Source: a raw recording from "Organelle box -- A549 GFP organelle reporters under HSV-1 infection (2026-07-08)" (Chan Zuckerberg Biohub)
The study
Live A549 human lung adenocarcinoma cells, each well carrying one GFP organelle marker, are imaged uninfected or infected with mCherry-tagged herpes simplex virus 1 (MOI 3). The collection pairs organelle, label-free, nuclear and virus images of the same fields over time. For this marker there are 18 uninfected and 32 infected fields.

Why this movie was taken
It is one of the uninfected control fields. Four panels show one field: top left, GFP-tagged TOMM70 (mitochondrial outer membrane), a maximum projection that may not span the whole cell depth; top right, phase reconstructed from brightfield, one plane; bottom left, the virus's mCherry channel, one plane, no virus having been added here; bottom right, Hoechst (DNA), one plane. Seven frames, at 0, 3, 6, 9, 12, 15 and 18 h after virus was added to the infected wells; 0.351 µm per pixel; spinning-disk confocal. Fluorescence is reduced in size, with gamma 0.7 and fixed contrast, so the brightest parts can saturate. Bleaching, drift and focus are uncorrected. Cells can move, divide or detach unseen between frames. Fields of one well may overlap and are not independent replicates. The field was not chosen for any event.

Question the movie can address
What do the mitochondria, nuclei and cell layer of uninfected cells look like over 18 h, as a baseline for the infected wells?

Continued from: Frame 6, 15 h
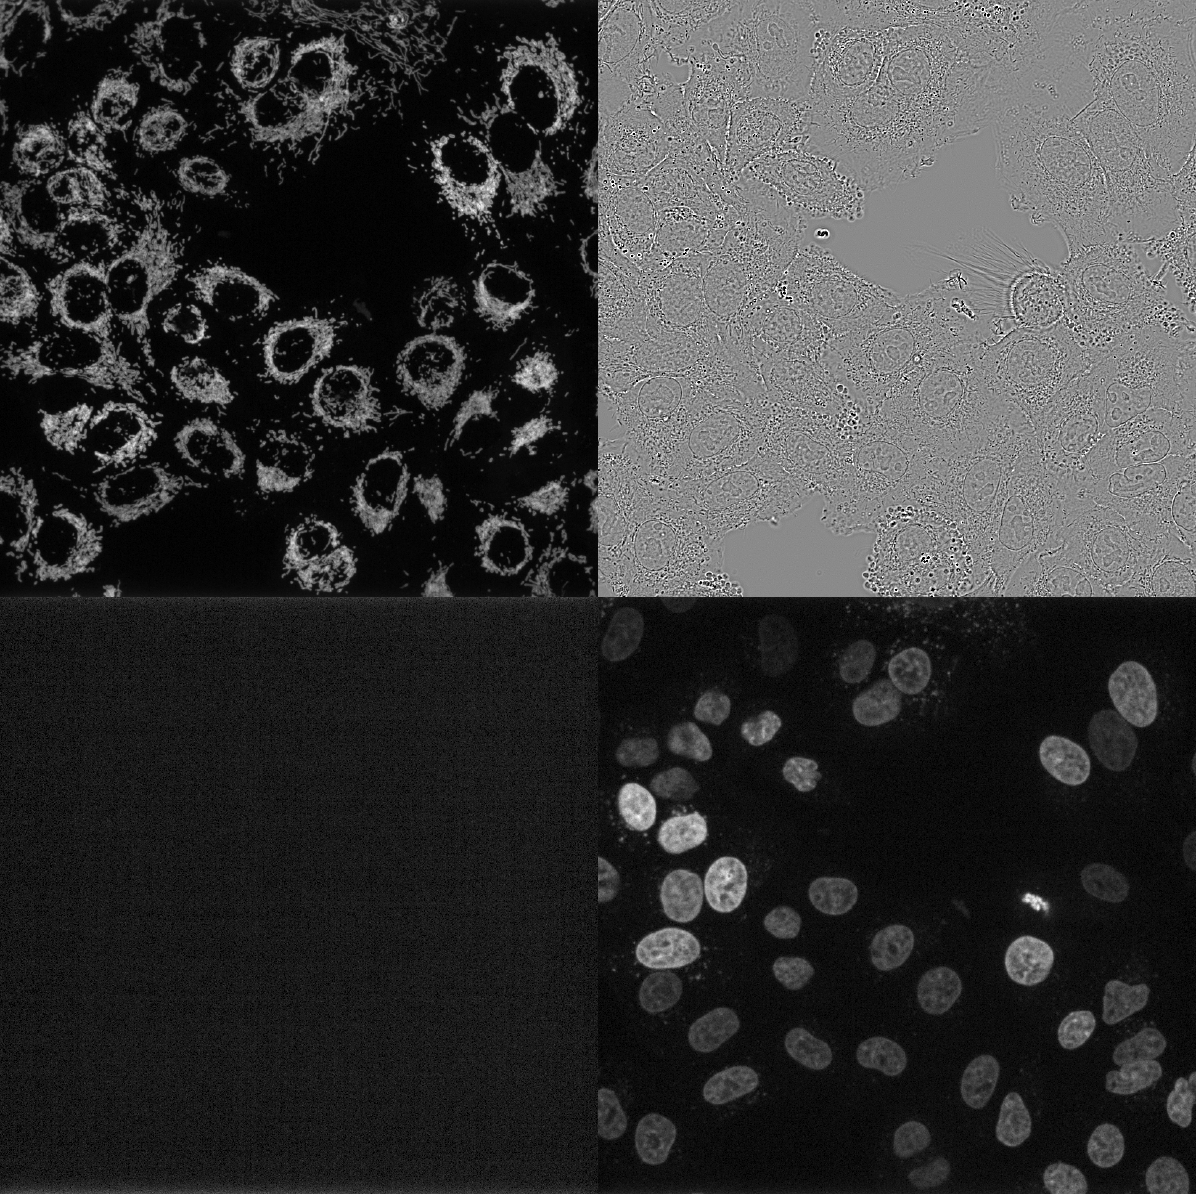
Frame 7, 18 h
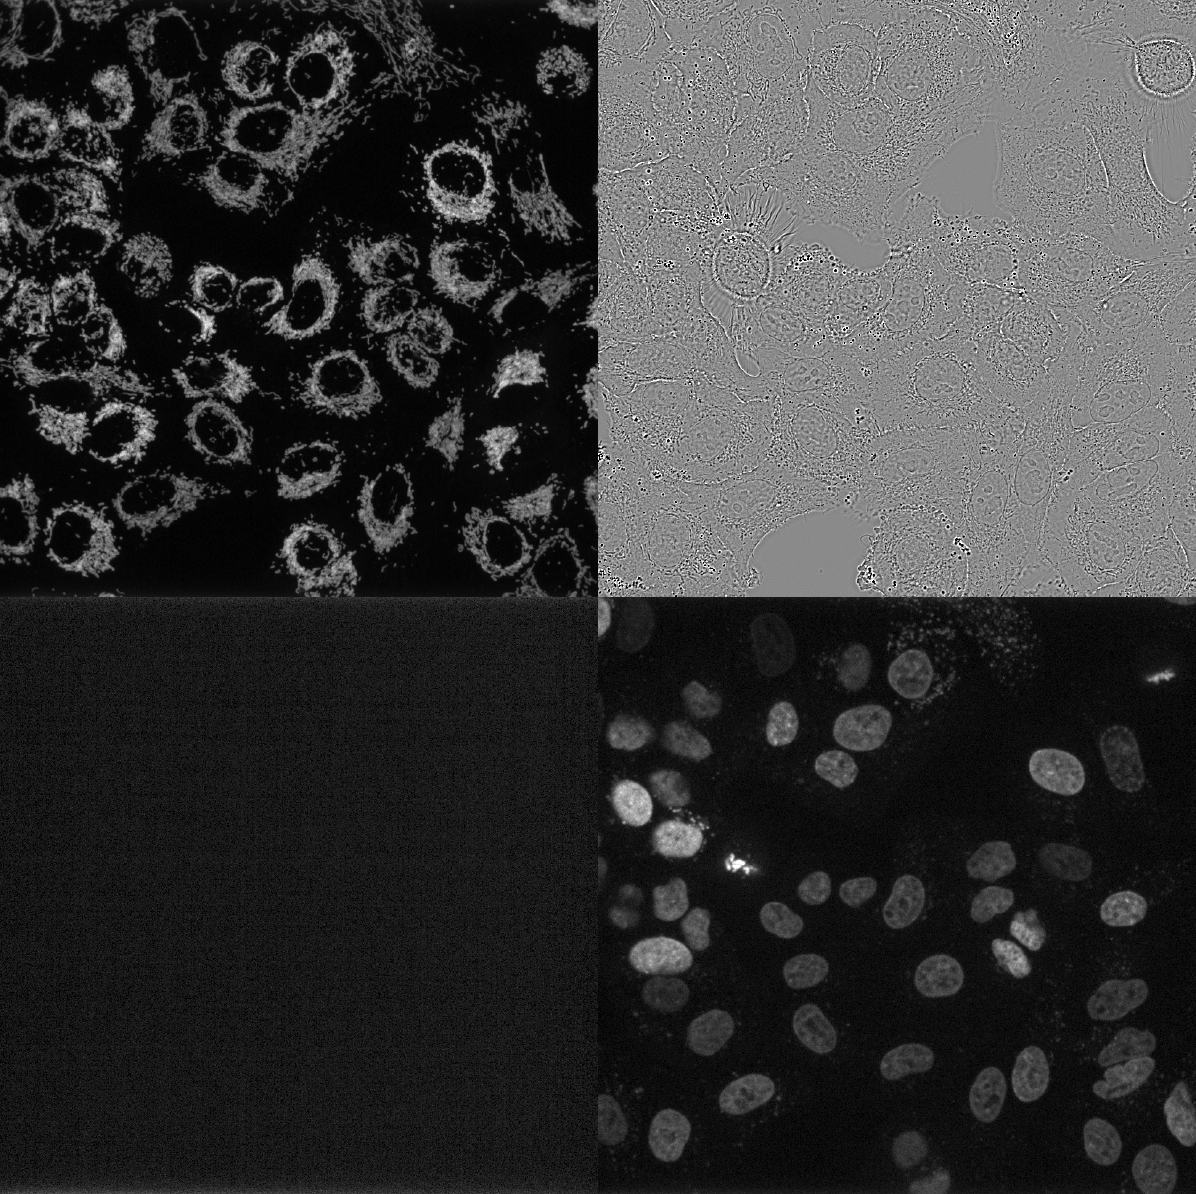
The uninfected cells keep dividing, and the partner left in interphase at 15 h has probably divided too: two small nuclei with mitochondrial rings or crescents have replaced it. Division within hours of the other cell fits sisters whose cycles have drifted slightly apart.

The 15 h metaphase cell has apparently left two smooth daughter nuclei. Just below, a round nucleus has yielded a closely apposed pair with textured chromatin, probably in early G1. All four have dense thread-like networks, again suggesting quick recovery after mitosis.

Two more cells have rounded on retraction fibres: one near the upper right edge carries a chromosome bar, consistent with metaphase, and one at left has an irregular cluster, consistent with prometaphase. The left one had lain against another nucleus since 0 h, and that neighbour has now been replaced by two smaller nuclei, so a second adjacent pair divides within hours of each other. Both rounded cells show dispersed short pieces and about half or less of their earlier TOMM70 signal, so some of the thinning probably reflects mitochondria above the imaged depth. Beside the upper one, a cell has stretched, its mitochondria now aligned along its length, perhaps on reoriented microtubules.

The central gap has shrunk to two small remnants, although rounding has opened a new space at right. mCherry remains at background, so these local, apparently reversible changes form the baseline.

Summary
A549 cells are a proliferating, crawling epithelial line whose TOMM70-marked mitochondria are reshaped as the cells spread and divide. At 0 h the cells formed a loose sheet with thread-like networks around smooth interphase nuclei. Divisions recurred asynchronously. A mitotic candidate at 3 h was followed by two nuclei at 6 h, and another cell at 6 h held separating chromatin masses with fragmented mitochondria around both. By 9 h its likely daughters had mostly thread-like networks again, consistent with shared inheritance and refusion. Cells rounded in mitosis retracted onto fibres, clearest at 12, 15 and 18 h, and their visible mitochondria became shorter, dispersed pieces. Their projected TOMM70 signal fell to about half or less of the interphase value, and the likely daughters of the 15 h cell together regained it by 18 h. Such a quick dip and return is more likely mitochondria leaving the imaged depth as the cell rounds than loss of mitochondria.

Visible nuclei rose from roughly 33 to just over 50, including edge cells, and bare ground fell from about 30% to 4% of the field. Division contributed to the rise in number, although migration may have too. Interphase networks stayed mostly threaded and shifted between rings, crescents and elongated arrays. DRP1-driven fission is a plausible mechanism here, but it was not measured.

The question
This field answers the baseline question clearly for overall appearance and partly for dynamics. All frames show mostly thread-like mitochondria in interphase, smooth or lobed nuclei and an attached sheet; 0 and 18 h show the increase in density best. Condensed chromatin occurs without virus at 3, 6, 12, 15 and 18 h, with strong rounding and mitochondrial dispersal clearest from 12 h, while 9 and 18 h support recovery after division. mCherry stays at background except for probable debris at 9 h.

Mitosis must therefore be separated from viral effects, and a dimmer, sparser network in a rounded cell should not be read as mitochondrial loss. Three-hour gaps hide mitotic duration and make lineages tentative. Single-plane Hoechst can miss nuclei, and one field cannot show the range among controls or any infection effect.

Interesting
1. The central close pair kept its mitochondria on the sides facing away from each other through 12 h; its members then probably divided by 15 and 18 h. A second adjacent pair at left also came close in time: at 18 h one had divided and the other was in prometaphase. Sisters may inherit similar cycle timing and, in the central pair, mirrored polarity. The crescents are clear, the kinship moderately likely. Image every 5–10 minutes from the birth of such pairs, with centrosome and microtubule markers.

2. The compact, granule-filled cell near the bottom kept two close, small nuclei throughout, without a visible division. It may be binucleate and arrested, or two tightly apposed cells. Confidence in binucleation is low to moderate. A membrane marker with z-stacks would settle the count; EdU and p21 staining would test arrest.

3. Extranuclear Hoechst-channel puncta became several times more numerous across the field by 18 h, densest in the top-edge cell with long, sparse mitochondria and around a neighbouring nucleus. They do not coincide with TOMM70 threads more than chance would give, which argues against mitochondrial DNA, though the two images differ in depth. Dye in lysosomes or autofluorescent granules is more likely. The puncta are clear, their identity is not. Test with LAMP1, anti-DNA staining and unstained controls.

